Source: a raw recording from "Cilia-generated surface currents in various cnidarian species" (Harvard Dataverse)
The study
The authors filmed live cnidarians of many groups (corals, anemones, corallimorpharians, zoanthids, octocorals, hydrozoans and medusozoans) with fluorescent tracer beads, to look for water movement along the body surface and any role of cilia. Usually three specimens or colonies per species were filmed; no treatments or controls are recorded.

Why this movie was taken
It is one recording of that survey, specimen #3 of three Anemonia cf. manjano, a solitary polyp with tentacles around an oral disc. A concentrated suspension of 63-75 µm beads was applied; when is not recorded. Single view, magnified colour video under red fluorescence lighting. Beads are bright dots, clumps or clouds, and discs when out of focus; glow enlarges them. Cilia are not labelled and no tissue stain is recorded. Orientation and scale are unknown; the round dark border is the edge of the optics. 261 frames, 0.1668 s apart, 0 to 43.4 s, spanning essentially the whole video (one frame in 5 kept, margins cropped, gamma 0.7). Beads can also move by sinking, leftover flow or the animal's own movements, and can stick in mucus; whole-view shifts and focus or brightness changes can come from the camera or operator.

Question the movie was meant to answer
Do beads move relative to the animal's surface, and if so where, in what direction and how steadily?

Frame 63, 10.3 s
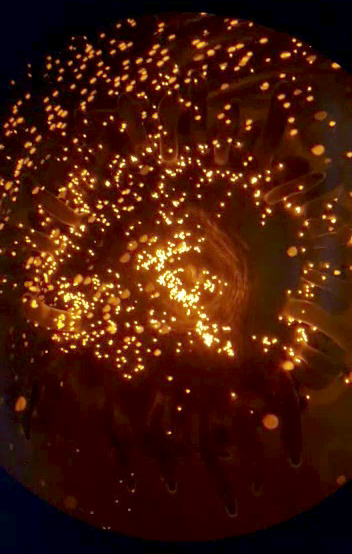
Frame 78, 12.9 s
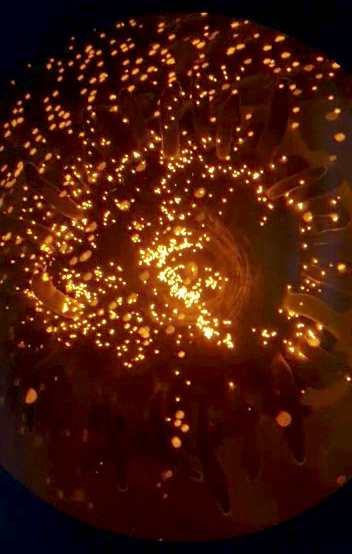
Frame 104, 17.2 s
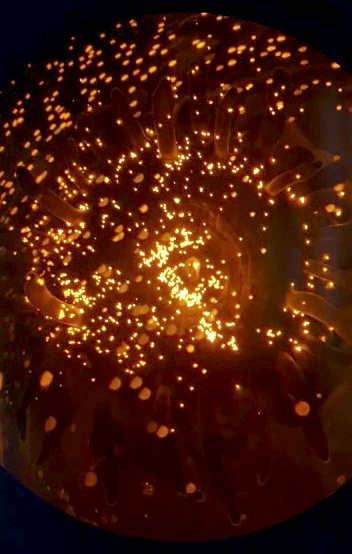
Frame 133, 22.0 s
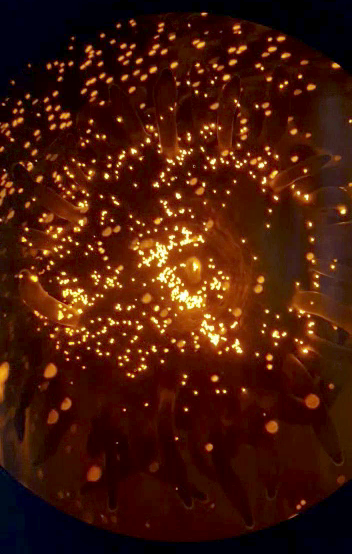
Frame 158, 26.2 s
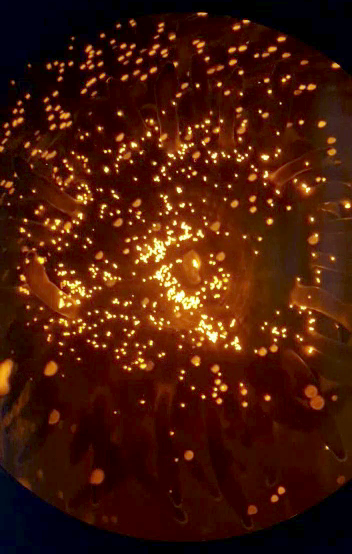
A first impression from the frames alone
The upper stream outruns the lower one, the reverse of what disc cilia acting alone would be expected to give. Seen (notes 17 and 19): blurred upper beads cover about 8% of crown width per second, while sharp beads near the disc go the opposite way at less than half that. Established: a ciliated wall drives water fastest close to the wall, and a return flow is usually broader and slower. Inference: cilia on the disc beneath the lower stream are an unlikely sole driver. Buoyancy, forcing at the tentacles, or flow imposed on a larger scale fits better. Beads rolling in near-wall drag could lower the apparent lower speed, so this is a lead and not a proof.

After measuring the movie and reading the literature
Two opposed streams run at roughly equal speed
Over this sea anemone, sharp beads drift one way and blurred beads drift back, but freely moving beads in the two streams go at similar speeds (agreement no better than about a third either way), so the claimed more-than-twofold excess of the upper stream is not borne out, and the clip overlaps the specimen #1 recording at 3.5 times its speed.

No test here can identify the driver: there is no blank dish, cilia arrest, side view or temperature record, and depth is read only from unsigned defocus. What follows concerns one recording.

Two opposed streams are real. Sharp beads cross from upper left to lower right while blurred beads go back: 196 of 283 neighbouring sharp-blurred pairs are opposed, against 6% of 2251 sharp-sharp pairs.

The claim that the blurred stream runs over twice as fast fails for freely moving beads. Medians over the crown, frames 63-261, are 3.79 (41 tracks) and 3.81 px/frame (108 tracks), ratio 1.00, CI 0.83-1.23; opposed pairs give 1.06, with about 16% above 2. Evidence the other way must be stated. On the same interval the finer-sampled copy gives 1.34 (1.12-1.71) where main gives 0.84 (0.70-1.42), so equality holds only to about a third. The sharpest beads (FWHM below 3 px, n=47) have a median of 0.65 px/frame because 55% creep; restricted to the stream direction their ratio is 1.50, with a wide interval reaching past 2. Pooling creeping and free beads probably produced the first reader's figure; slow movement of beads touching tissue is also the caveat that reader gave.

The file overlaps another. 86 of 261 frames match the #1 excerpt at correlation >0.99 with a slope of 3.500, specimen #2 giving 0.04. Durations suggest the rest matches too, but this is inferred. It is thus not an independent third animal, and if #1 plays in real time its speeds are 3.5 times too high.

Is disc ciliature the sole driver? The reader's doubt is plausible, on other grounds. Followed bead by bead, sharp beads are as fast outside the crown as on its left side (38 of 67 slower later, ratio 0.96), and clearly slow only past the mouth (19 of 23, ratio 0.70). They do not speed up over the disc. Twenty beads make a clean inward-to-outward turn, and 19 blur as they do so; the opposite turn was caught only 5 times with mixed blur change, so a closed loop is not shown. Flow lasts about 145 s without decay. A tank-scale roll fits best, at about 60%; its cause is inference.

The source paper, PMC13111671, reports no surface-associated flow in Anemonia. Specimen #2 lacks opposed layers, but with only 32 blurred tracks. Coral vortices that vanish on cilia arrest are known. Frame thinning, glow, blur cut-offs and projection could shift the speed ratio, though they could not create opposite directions. A ciliary contribution remains possible; the reported twofold speed inversion is not established.

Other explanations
(a) Cilia on disc or tentacles drive the lower stream, return above (about 20%). For: opposed layers; roughly equal speeds weaken the reader's argument against it. Against: full speed outside the crown and no acceleration over it, paper's negative for Anemonia, layers not seen in #2. Not excluded: no cilia arrest, and nothing resolved within 0.1 mm of tissue.
(b) Leftover pipetting flow (about 10%): the paper says filming began after water settled and no decay is seen, though groups are small (6-14 upper tracks per interval).
(c) Bead-laden density current or sinking (about 10%): sedimentation <1 cm/min could matter at these unknown speeds; simple sinking cannot give two opposite layers, a density current could.
(d) Camera motion: rejected for the opposed directions, since stuck beads stay while others pass both ways.
(e) Tracking bias: matters at about a third (0.84 vs 1.34 on the same interval), not enough for 2:1 in free beads.

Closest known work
Nearest: PMC13111671 (opened, passages), same dataset, Anemonia scored as lacking surface flow; what remains beyond it is only the description of opposed layers in one recording and the duplicate-footage overlap. PMC7200650 (opened, passages): Porites, vortices of 200-500 um absent when cilia are arrested; has the control missing here. PMC13319206 (opened, passages): black corals, vortex speed rises near ciliated tissue; side-view PIV. Searches 15-17 and 23-25 gave no direct match for anemone two-layer flow.

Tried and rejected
2:1 ratio by region, window, minimum speed, linking limit and blur sub-bin: not recovered for free beads; not excluded for FWHM<3 px (ratio 1.50, CI 0.96-5.38) or the right half. First U-turn count (68; 41 rising, 9 falling) included jittering attached beads, and is replaced by 19 of 20. 'Slows steadily across the disc' from pooled steps narrowed to slowing on the far side by within-track test. #1 as replicate: rejected. Depth in mm: not attempted, defocus is uncalibrated and unsigned.
Could processing produce the result? Keeping one frame in 5 limits linking of fast small beads and, with the 7-11 px limit, can bias either stream; gamma and glow alter bead width; FWHM cut-offs choose the groups; projection superposes layers. None of these makes opposite directions, but they can shift the ratio. No duplicated consecutive frames. The #1 excerpt (12-62 s) prevents matching the rest of main.

